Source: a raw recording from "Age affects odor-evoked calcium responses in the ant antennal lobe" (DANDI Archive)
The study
The authors image odour-evoked calcium in the antennal lobe of living clonal raider ants (Ooceraea biroi), asking whether odour coding differs between young, nurse-like ants (about two weeks old) and older, forager-like ants (about two months old). Ants received five general odorants and two alarm pheromones, at 3% or 48% in paraffin oil.

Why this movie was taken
It is one trial of many, not chosen for what it shows, and may be uneventful. A 20-day-old worker (line B; ie1-DsRed, ObirOrco-QF2, 15xQUAS-GCaMP6s) gets 48% 4-methyl-3-heptanone, an alarm pheromone, triggered from 2.4 to 7.4 s. GCaMP6s reports calcium in Orco-positive olfactory sensory axons in the glomeruli. Right antennal lobe, two-photon; up lateral, right anterior, though the picture may be rotated or mirrored. Top row: mean of 4 planes 25-70 µm deep; bottom: 4 planes 85-130 µm. Left: fluorescence, contrast set per row. Right: dF/F against the first 3 volumes (dark grey no change, brighter a rise, black a fall). 40 volumes, 1.21 s apart, 0-47.18 s; 0.385 µm per pixel. Only 8 of 33 planes are used, so glomeruli elsewhere are missed. Planes are aligned in x and y only: depth shifts can cause flicker or lobe-wide mottling, and bleaching can cause slow dimming; neither is corrected.

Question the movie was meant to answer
Does fluorescence in the antennal lobe change around the odour period, and if so where, when and for how long?

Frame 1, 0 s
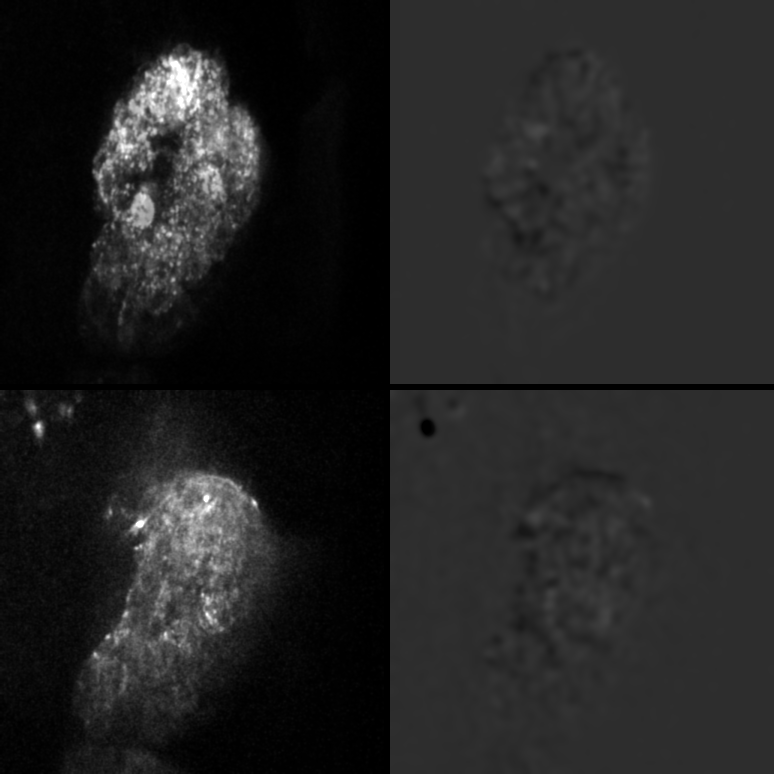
Olfactory sensory axons fill this antennal lobe, the ant brain's first relay for smell. Each sensory neuron in the antenna typically expresses one odorant receptor together with the co-receptor Orco. Axons sharing a receptor generally converge on one glomerulus, where they synapse onto projection neurons and local interneurons. Clonal raider ants have about 500 glomeruli, so an odour's identity can be carried by which of them are active. When an odour opens the receptor channels, spikes reach the terminals, voltage-gated calcium channels open, and GCaMP6s brightens. The projection and local neurons are unlabelled, so this movie reports input to the lobe, not its output.

The experiment will test which axons respond to 4-methyl-3-heptanone, an alarm pheromone. In earlier work on this species, alarm pheromones activated only a few glomeruli, so a small, local rise is plausible.

The lobe is now at rest, 2.4 s before odour. Resting GCaMP6s fluorescence outlines densely packed terminals, including a few distinct oval, glomerulus-like patches in the shallower planes. This brightness reflects indicator level and axon density as well as calcium, so it does not itself mean activity. The dF/F maps show only faint mottling, with no glomerulus standing out, as expected since this volume belongs to the baseline.

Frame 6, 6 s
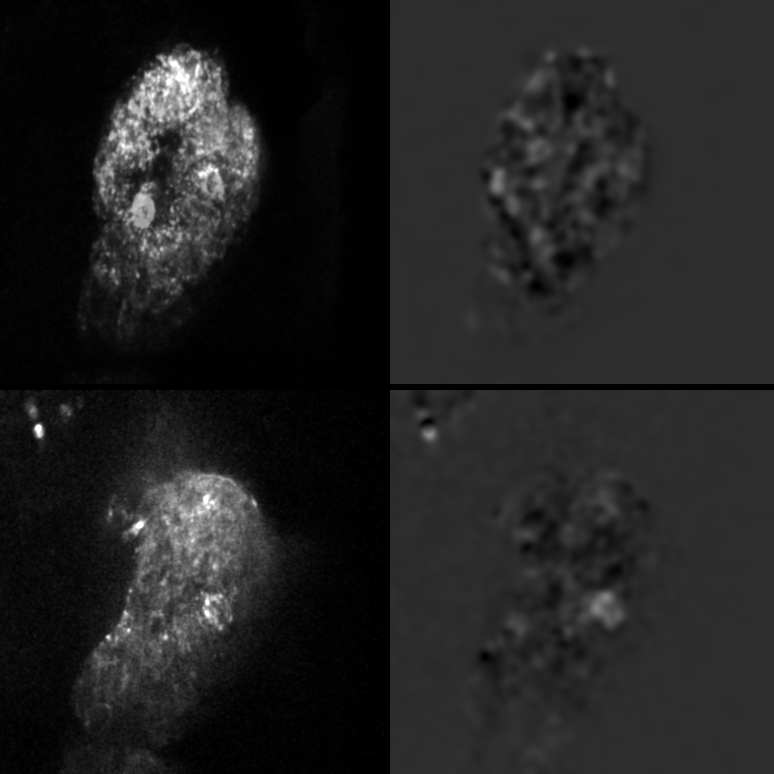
Olfactory sensory axons in one glomerulus-sized patch of the deeper lobe are now taking up calcium, most likely because their receptors detect the alarm pheromone. In dF/F the patch was indistinguishable from its surroundings about 1 s after the odour trigger, appeared at about 5 s, and is stronger now, with the odour still on. That lag probably combines odour travel to the antenna with the slow rise of GCaMP6s.

The raw fluorescence brightened there too: part of a ring of bright spots was already faintly visible before odour, and it now stands out around a dimmer core. In honeybees, sensory axons branch mainly in the outer region of each glomerulus (PMC4148592), so this may be one glomerulus seen in cross-section.

A tiny cluster of terminals at the tapering end of the shallower lobe begins to brighten in the same volume, at about 5 s, and has roughly doubled by 6 s. It is so dim at rest that dF/F barely shows it. It could be a second, smaller input.

The rest of the deeper lobe shows no comparable rise, which fits sparse coding. Shallower axons show stronger mottling, but rises and falls lie side by side, including a bright spot at the lobe's edge; tissue shifting in depth could explain this, so I would not call it a response.

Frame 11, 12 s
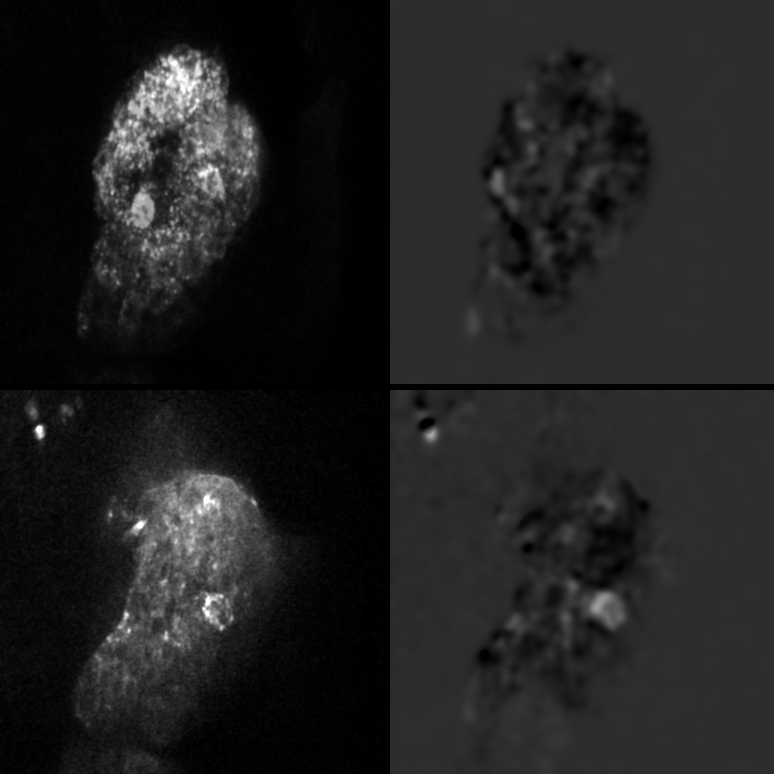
The sensory axons of the deep glomerulus are holding their calcium signal well past the odour. The patch strengthened until about 9 s and is still near that level at 12 s, almost 5 s after the trigger ended. GCaMP6s clears over a second or two, so indicator lag alone is a poor explanation. Probably pheromone lingers around the antenna or its receptor neurons keep firing; this movie cannot separate these. The raw fluorescence now shows a cleaner bright rim, strongest on one side, around a dim core; the rim has brightened much more than the core, strengthening the single-glomerulus reading.

The small cluster at the tapering end of the shallower lobe has kept brightening since about 5 s, to more than three times its resting fluorescence, while axons beside it dimmed. Its bright points now form a ring less than 10 µm long, like a very small glomerulus. A repeat trial of this odour in the same ant shows the same rise at the same place, so a second, slower input is likely, although an odour-triggered shift in depth could also repeat.

A fainter ring of terminals at the rounded end of the deeper lobe has also edged above baseline since about 5-7 s. The repeat trial lacks it, so depth shift is the simpler reading.

Many other axons have dimmed, notably along one side of the shallower lobe and next to the active glomerulus. Inhibition of terminals is possible, but bleaching and depth shift are simpler explanations.

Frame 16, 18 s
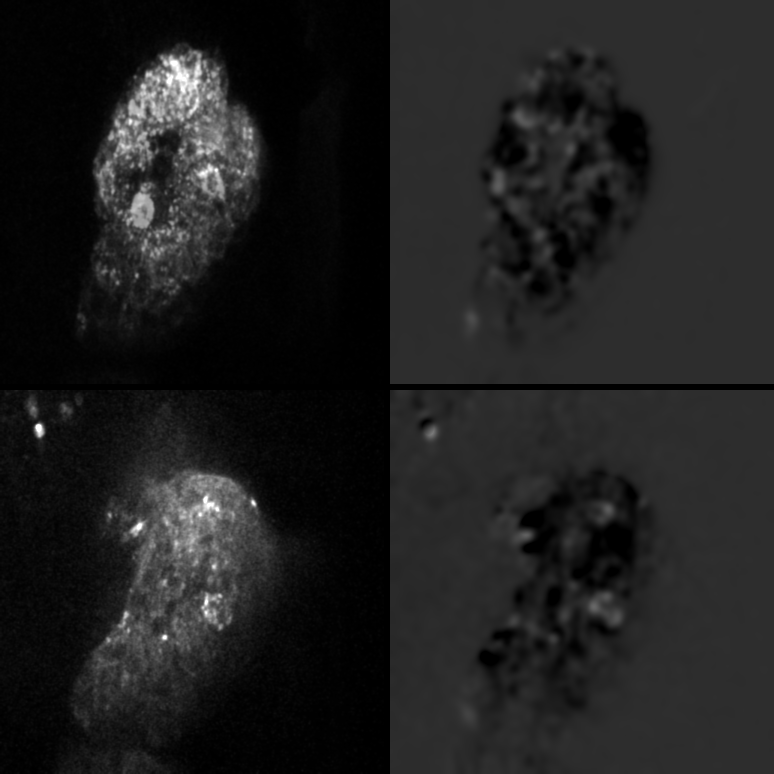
The axons of the responding glomerulus are returning toward resting calcium, but slowly. Their dF/F signal declines gradually from 12 s, and by 18 s it is clearly weaker and patchier, while the bright rim in the raw fluorescence has dimmed. The glomerulus is still above its surroundings almost 11 s after the trigger ended, so its receptor neurons are probably still firing at a falling rate as residual pheromone clears, though slow calcium removal from the terminals could contribute.

The dimming elsewhere has deepened, especially next to this glomerulus and along one side of the shallower lobe. Inhibition driven by the active glomerulus would be expected to ease as that input fades, so this trend favours bleaching or depth drift. The same dimming exaggerates the glomerulus's decline: compared with the rest of the deeper lobe, it keeps about 60% of its peak rise.

The small cluster at the shallower lobe's tapering end is near its brightest, roughly four times its resting fluorescence, although the deep glomerulus is already fading. If this is odour input, it builds more slowly; a nearby bright strand is fading as well, so depth drift may contribute. No other glomerulus has convincingly joined the response.

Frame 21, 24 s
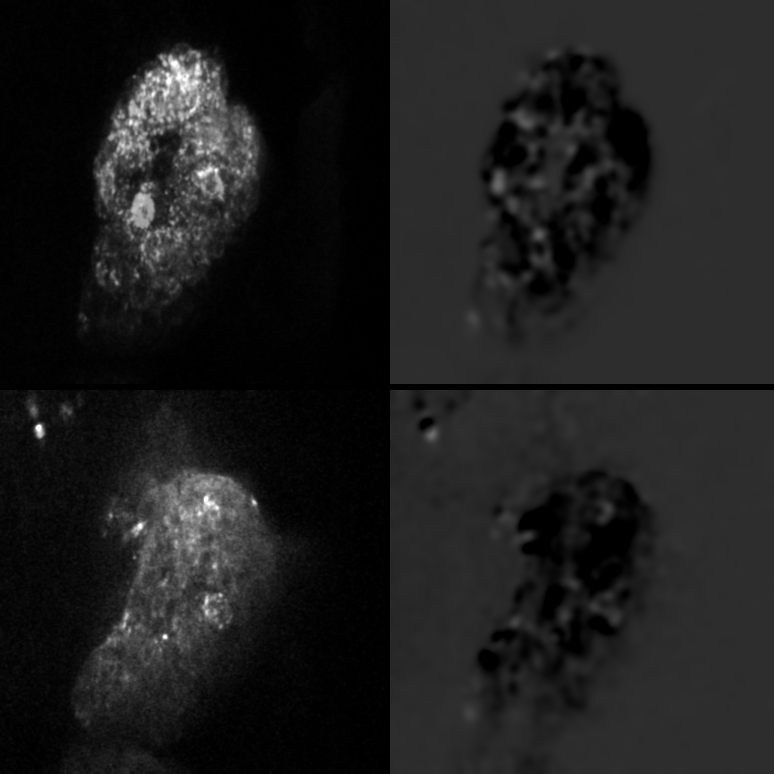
The responding glomerulus's sensory axons have lost much of their calcium signal, almost 17 s after the trigger ended, but probably not all. Their dF/F is still visible at 21 s, then falls to a faint remnant by 24 s, while a strip along one edge drops below baseline from about 22 s. Yet the lobe has dimmed by almost 20%, and compared with it the glomerulus is still about 20% above its starting level, more than a third of the peak rise. The decline is gradual, as expected if receptor neurons fire less while residual pheromone clears, with slow calcium removal from the terminals possibly adding to it.

The below-baseline strip probably is not true inhibition: much of the lobe is still dimming, including axons far from this glomerulus, so bleaching or depth drift could push it there. For the same reason, near-zero dF/F does not prove calcium is back at rest. The glomerulus's rim still stands out in the raw fluorescence, which could combine residual calcium with densely labelled terminals.

The cluster at the shallower lobe's tapering end has passed its maximum but is still about three times its resting fluorescence, so it fades much later than the deep glomerulus. No other glomerulus shows a late response.

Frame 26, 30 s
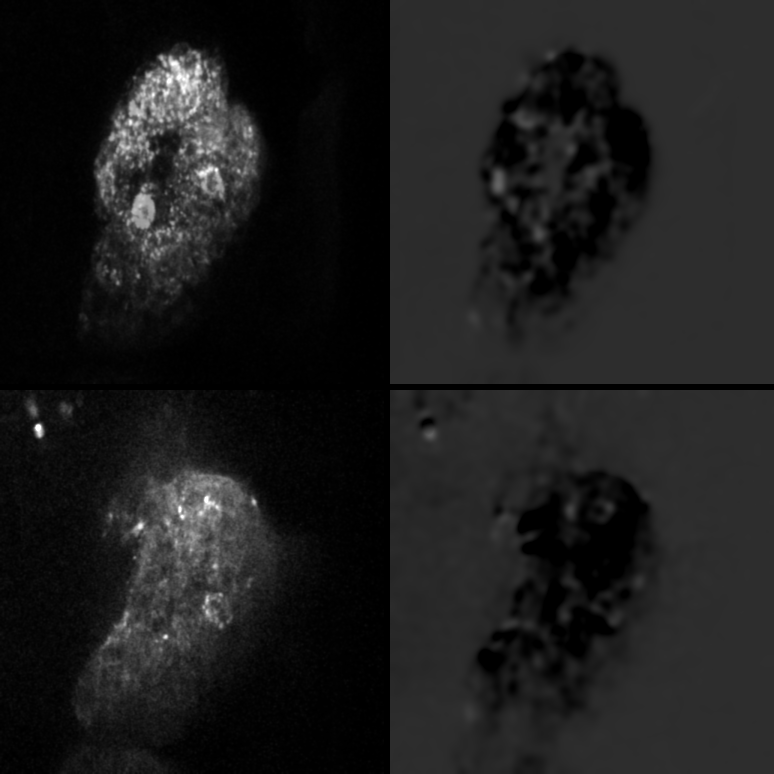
The responding glomerulus's sensory axons have slipped below their starting fluorescence together with the rest of the deeper lobe, about 23 s after the trigger ended. Only faint patches remain in dF/F beside the below-baseline strip. Compared with the dimming lobe, the glomerulus is still slightly raised, by about a quarter of its peak, but other patches now vary almost as much, so the end of the odour response cannot be dated closely. The raw rim persists, which increasingly looks like dense labelled terminals, though a small calcium residue could be hidden by the dimming.

At the rounded end of the deeper lobe, a small cluster of axon terminals brightens between 24 and 25 s and stays visible through 30 s, next to the faint ring seen there since early in the trial. A late or spontaneous burst in another set of axons is possible. However, the step comes about 18 s after odour, is completed in one volume, fades only slightly, and accompanies further darkening around it. A small depth shift bringing bright terminals into the imaged planes is therefore more likely.

The cluster at the shallower lobe's tapering end fades slowly. It dips at 30 s, yet is still at least twice as bright as at rest.

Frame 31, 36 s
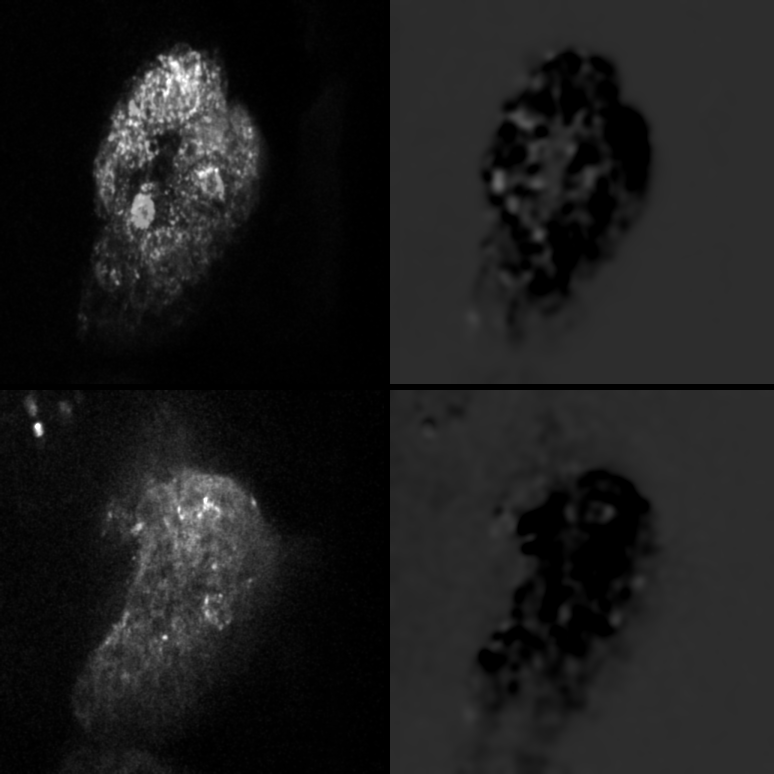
The sensory axons of the responding glomerulus show no renewed calcium signal, almost 29 s after the trigger ended, so the input that followed the pheromone has not rebounded. The glomerulus and its surroundings are mostly below baseline in dF/F, and even relative to the dimming lobe it no longer stands clear of other patches. The rim in the raw fluorescence persists but is weaker, as bleaching or depth drift of densely labelled terminals would produce.

The ring of terminals at the rounded end of the deeper lobe hovers near its baseline while the tissue around it dims, so it still stands out by contrast. A burst of firing would usually decay over such a time, so this steadiness further favours a lasting depth shift, although sustained activity is not excluded. Bright objects outside the lobe flip between paired rises and falls from one volume to the next, showing that small movements do reach dF/F.

The cluster at the shallower lobe's tapering end is still more than twice its resting fluorescence and declining slowly. Such a long tail could be lingering input or a lasting shift in depth. No other glomerulus shows a convincing late response.

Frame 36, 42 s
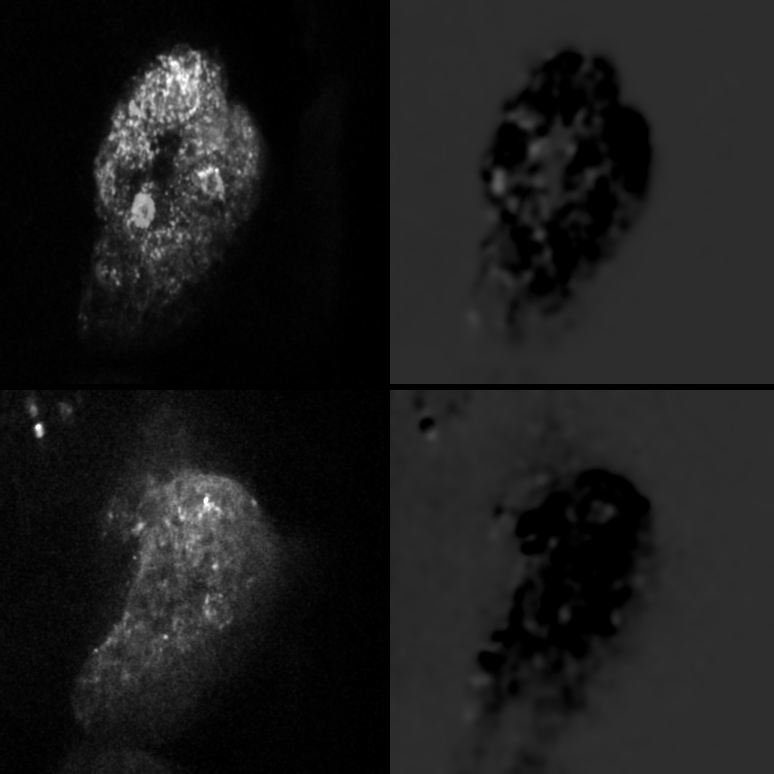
The sensory axons of the responding glomerulus stay quiet almost 35 s after the trigger ended: no positive patch returns in dF/F, and the rim in the raw fluorescence is fainter still. The pheromone-evoked input therefore shows no late second phase in these planes.

The clearest change, in the shallower lobe, is probably not neural. Many scattered axon patches above baseline weaken or vanish together at 39 s, then return in nearly the same pattern at 40 s. Calcium falling and recovering across unrelated terminals within one volume is unlikely, and GCaMP6s decays too slowly to follow it easily. A brief tissue movement fits better, supporting the view that much of this mottling reflects displacement rather than firing.

The spot at the shallower lobe's tapering end survives that volume, so it is not simply part of this movement, though slow drift remains possible. The ring at the deeper lobe's rounded end also persists, somewhat less distinctly, without a burst-like decay.

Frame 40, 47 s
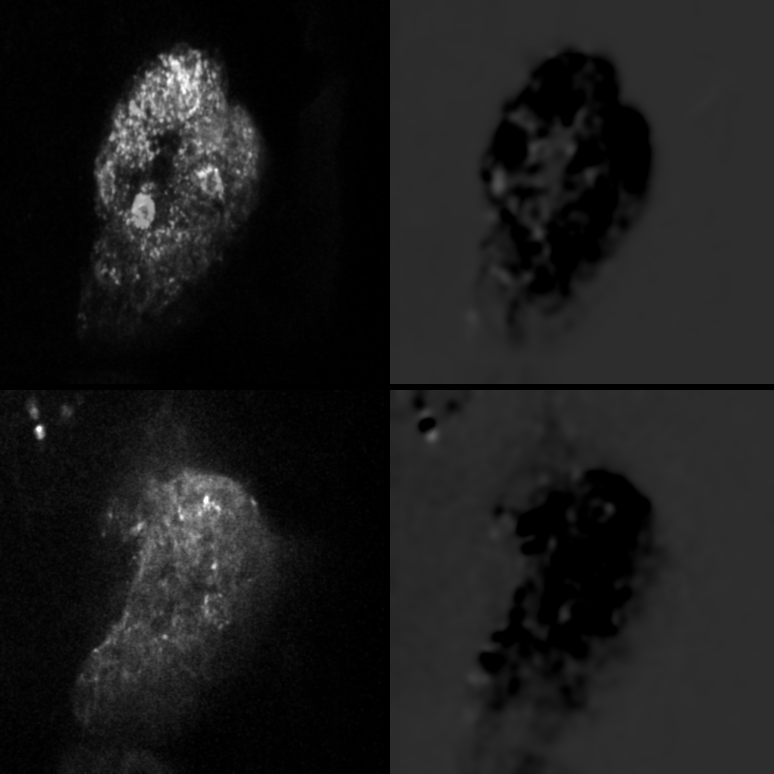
The responding glomerulus's sensory axons end the recording without a second calcium rise, almost 40 s after the trigger ended. Only faint flecks remain near its margin, and they do not grow, while most of the deeper lobe stays below baseline. The fading rim in the raw fluorescence therefore probably marks dense labelled terminals, though bleaching or drift could still hide a small calcium residue.

The ring of terminals at the deeper lobe's rounded end weakens around 45-46 s and is clearer again at 47 s. This flicker without lasting decay still favours displacement over a burst. The cluster at the shallower lobe's tapering end remains about twice as bright as at rest.

Across the trial, one glomerulus responded convincingly: calcium rose by about 5 s, was strongest at about 9-12 s, and then fell gradually, reaching the level of its surroundings' scatter at about 30 s once lobe-wide dimming is allowed for. The tapering-end cluster probably responded too, starting at about 5 s but peaking only at about 16-20 s. That fits sparse alarm-pheromone input, but one trial and 8 of 33 planes cannot show how many glomeruli responded.

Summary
Olfactory sensory neurons in the antenna turn odour binding into spikes. Their axons generally converge by receptor type onto glomeruli, where calcium entry accompanies transmitter release. GCaMP6s reports that calcium in the axons, so this movie shows sensory input, not the lobe's output.

At 0 s no glomerulus stood out in dF/F. The pheromone was triggered at 2.4 s, and by about 5 s axons in one glomerulus of the deeper lobe gained calcium. The signal was strongest at about 9-12 s, roughly 40% above rest, and weaker by 18 s. It looks almost gone by 24 s, but compared with the dimming lobe more than a third of the rise remained. There was no rebound by 47 s. It therefore outlasted the 5 s pulse, probably because pheromone lingered, receptor neurons kept firing, or both; slow calcium removal may add to this.

A tiny cluster of terminals at the shallower lobe's tapering end also began to brighten at about 5 s, reached roughly four times its resting fluorescence at 16-20 s and faded slowly. It is probably a second, slower input.

Most other axons showed no convincing response. Much of the lobe dimmed progressively and unevenly, by about 30% overall, probably from bleaching and depth drift. Sparse activation is the pattern earlier work in this species found for alarm pheromones.

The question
Mostly yes. Fluorescence rose around the odour period in one compact glomerulus of the deeper planes, and probably in a much smaller site in the shallower planes. The deep glomerulus rose by about 5 s, peaked at 9-12 s and declined over the next 20 s or so. The 0, 12 and 24 s frames show this best: no patch, then a bright patch with a ringed rim in the raw fluorescence, then a remnant. The 36 and 47 s frames show no return.

The onset and location are clear, and a second trial of this odour in the same ant activated the same glomerulus and the same tapering-end cluster. Isopropanol instead raised calcium across most of the lobe, so the narrow pattern is not a limit of the recording. The end is less clear, because uncorrected dimming shortens the apparent decay: in raw terms the glomerulus reaches its starting level by about 24 s, but relative to the lobe it stays raised until about 30 s. Whether other glomeruli responded is unresolved, since most planes are missing and there is no paraffin-oil control here.

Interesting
1. The active glomerulus's signal sits in a bright rim around a dim core, and the rim brightened much more than the core. Its sensory terminals may be concentrated peripherally, as in honeybees (PMC4148592), leaving the core to other neurons. Moderately sure; high-resolution stacks with synaptic and projection-neuron labels would test it.

2. One oval glomerulus in the shallower lobe stays bright throughout without a clear odour response, dims less than its neighbours, and stays flat even when isopropanol excites most of the lobe. It may have dense axons, strong indicator expression, tonic firing or receptors for another class of odour. The brightness is certain, the cause unknown; compare it with a calcium-independent axonal label, and silence the antennal input.

3. The tapering-end cluster rises with the odour but peaks about 8 s after the deep glomerulus. It may be a very small glomerulus with slower receptor neurons. A depth shift triggered by the odour is the main alternative, because a strand beside it fades in this trial. Its return in the repeat trial, where the mottling elsewhere differs, makes input my leading guess, with moderate confidence. A much weaker rise below it in the deeper planes did not repeat. Oil-only trials with full-depth, three-dimensional alignment would separate these.

